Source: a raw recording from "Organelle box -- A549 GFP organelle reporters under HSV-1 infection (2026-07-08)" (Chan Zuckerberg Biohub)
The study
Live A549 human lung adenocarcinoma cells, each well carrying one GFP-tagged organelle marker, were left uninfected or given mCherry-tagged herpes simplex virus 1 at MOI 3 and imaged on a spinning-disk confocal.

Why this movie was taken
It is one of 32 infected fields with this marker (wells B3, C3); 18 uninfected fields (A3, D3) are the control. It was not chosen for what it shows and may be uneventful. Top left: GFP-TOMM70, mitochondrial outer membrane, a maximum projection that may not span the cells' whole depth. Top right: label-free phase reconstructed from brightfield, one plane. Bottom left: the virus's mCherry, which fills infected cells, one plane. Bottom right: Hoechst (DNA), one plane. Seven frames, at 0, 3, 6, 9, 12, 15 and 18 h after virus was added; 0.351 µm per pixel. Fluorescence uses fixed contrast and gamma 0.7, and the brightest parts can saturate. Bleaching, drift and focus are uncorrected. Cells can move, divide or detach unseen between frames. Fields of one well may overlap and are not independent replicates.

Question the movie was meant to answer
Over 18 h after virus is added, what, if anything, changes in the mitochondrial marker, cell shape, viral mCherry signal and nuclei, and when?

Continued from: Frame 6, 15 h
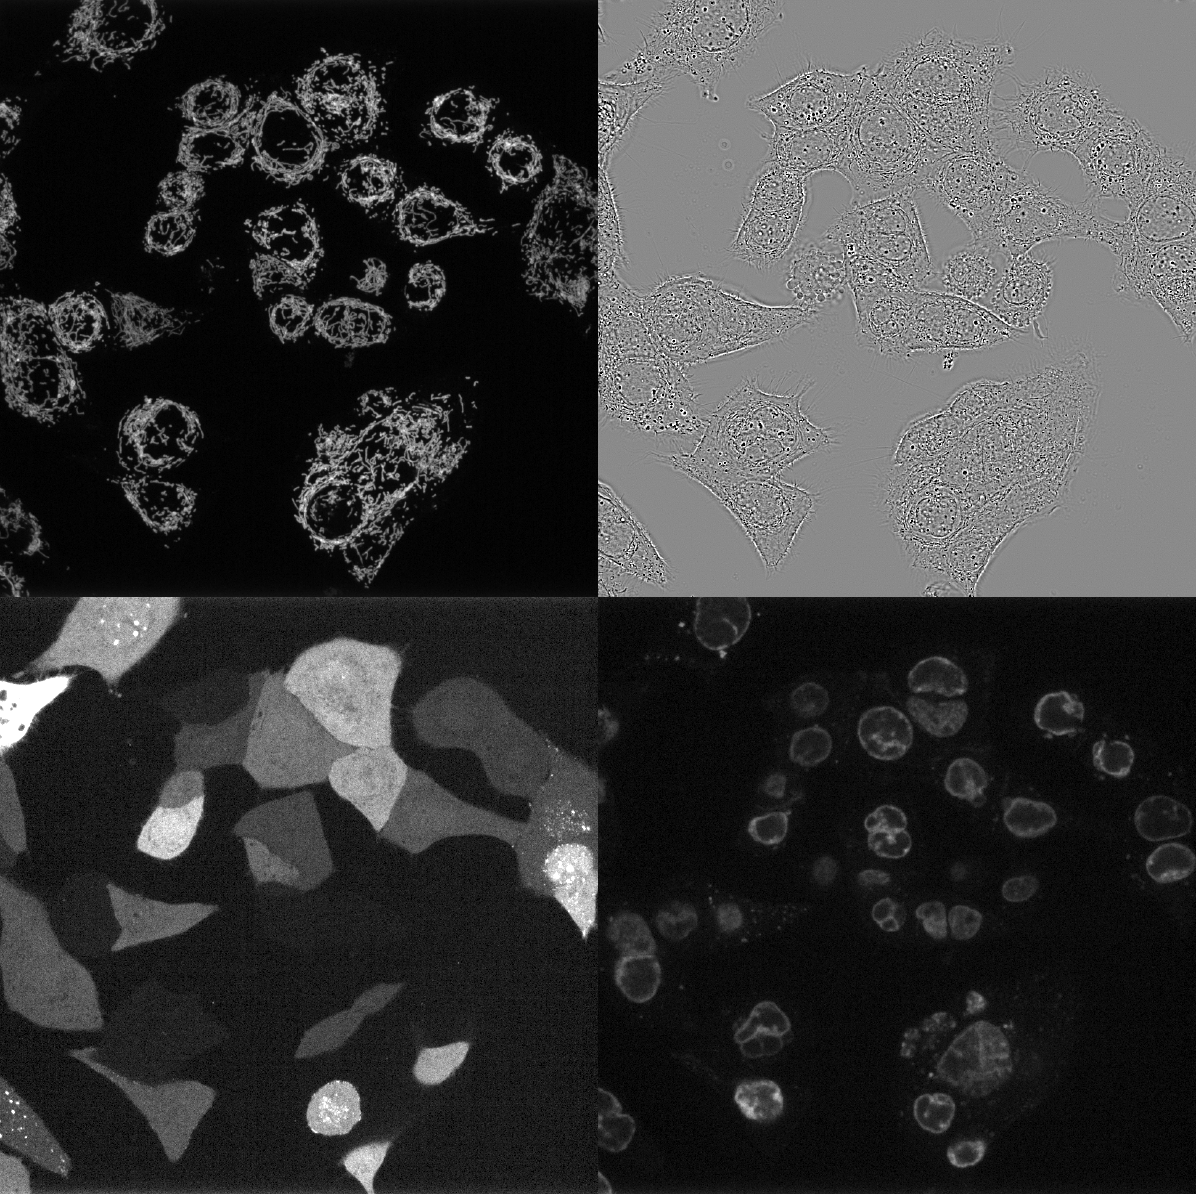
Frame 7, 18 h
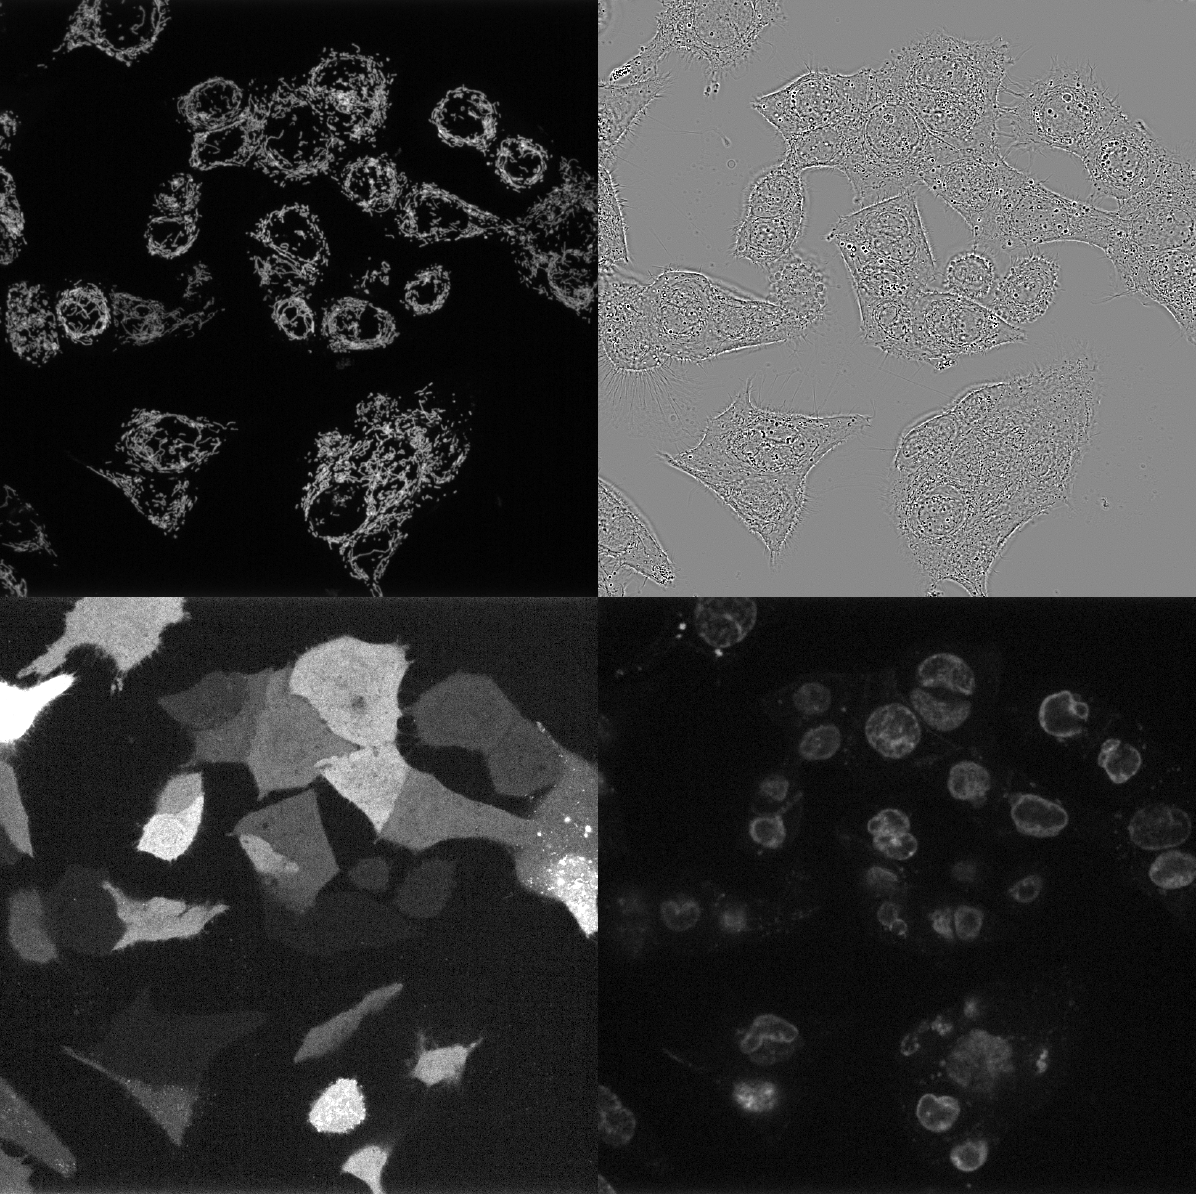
By 18 h infection has reached nearly the whole field, about 34 of 38 nuclei, yet this is still a live, attached population rather than one being lysed. It has not grown: nuclei number about as at 0 h, while three uninfected fields gained roughly 65-120%. Viral arrest of the cell cycle, known from other work [PMC5676043], fits. mCherry rises more slowly and has levelled off in some bright cells, but appears faintly in several compact cells that were dark at 15 h. One is a granular cell I called possibly dying, so it was probably still making protein; the other remains dark but shows mitochondria again.

The broad mCherry-positive cell at the sheet's edge has collapsed to a fraction of its area, leaving long retraction fibres, and its nuclei blur, probably as it rises. The compact cell beside the giant one now shows a small, broken, bright nucleus.

Chromatin rims persist in many nuclei. The mCherry puncta vanish from two of the three bright cells, so they were transient or left the plane; frilled margins and blurrier nuclei suggest a lower focus.

Mitochondria break up further. Beside the first positive cell, the long-threaded ring falls into scattered short pieces, and the giant cell's threads shorten. The weak lobed-nucleus cell instead loosens its ring as it spreads, so gathering can follow shape. Thread ends rise well above their 9 h level, as in other infected fields.

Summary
HSV-1 delivers its DNA to the nucleus and takes over transcription there; these A549 cells show the takeover unfolding unsynchronised. mCherry stayed at background at 0 and 3 h, appeared faintly in one spread cell at 6 h, and marked about 8 of 38 nuclei at 9 h, 21 of 34 at 12 h and 34 of 38 at 18 h, at very different levels. Chromatin moved to the rim of several mCherry-positive nuclei by 9 h and of many nuclei by 15 h, some of which swelled. That fits replication compartments, known from other work [PMC6832731], pushing host DNA outward, though they are unlabelled here.

Mitochondria formed longer threads from 3 h, longest around 9 h across the field. A few infected cells already had short pieces at 9 h; perinuclear rings appeared at 12–15 h, and threads broke up widely by 18 h. Cells began contracting at 6 h, before most had detectable mCherry; the sheet lost most area between 6 and 9 h, then held near 60% cover. At 18 h most cells remained attached, so widespread lysis had not begun, but they had not multiplied.

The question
The movie, with three uninfected fields, answers much of it. Viral expression is clear: absent at 0–3 h, first visible at 6 h, established at 9 h and widespread at 12–18 h. Nuclei are fairly clear: rims appear at 9 h and are common by 15 h, while uninfected nuclei almost never score, although focus varies in one plane. Extra Hoechst dimming begins at 6 h; most of the 3 h dimming is shared with controls.

Cell shape also separates: uninfected sheets expanded throughout and gained nuclei, while infected ones shrank from 6 h. Contraction does not track mCherry cell by cell, and wells may differ in handling.

Mitochondria are weaker. Lengthening to about 9 h and later shortening recur in two other infected fields but not in controls, and covered area falls as control area rises. Yet perinuclear rings also occur in uninfected cells, and cell shape matters.

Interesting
The giant cell stays near mCherry background through 18 h, keeps some long mitochondrial threads until 15 h and lacks a clear chromatin rim. It may resist or delay infection, or dilute a small amount of reporter in a large volume. I am fairly sure of the low signal, unsure of the cause. Viral-genome FISH and ICP4 staining, scored against nuclear size, would test it.

Nuclear reorganisation is uncoupled from reporter brightness: the weak lobed-nucleus cell has chromatin rims at 15–18 h. Replication may outrun reporter production there, or its odd nucleus may mimic a rim. I am moderately sure. ICP8 staining with labelled viral DNA, in z-stacks, would decide.

Mitochondrial gathering and fragmentation come apart. One infected cell coils long threads around its nucleus for hours, then breaks them up between 15 and 18 h; the lobed-nucleus cell merely loosens its ring as it spreads. Lost transport may precede fission. Other HSV-1 work reports both perinuclear clustering and fragmentation [PMC6132932]. My confidence is low to moderate. Faster 3D imaging with labelled microtubules and DRP1, plus a membrane-potential dye, in matched infected and uninfected cells would test it.

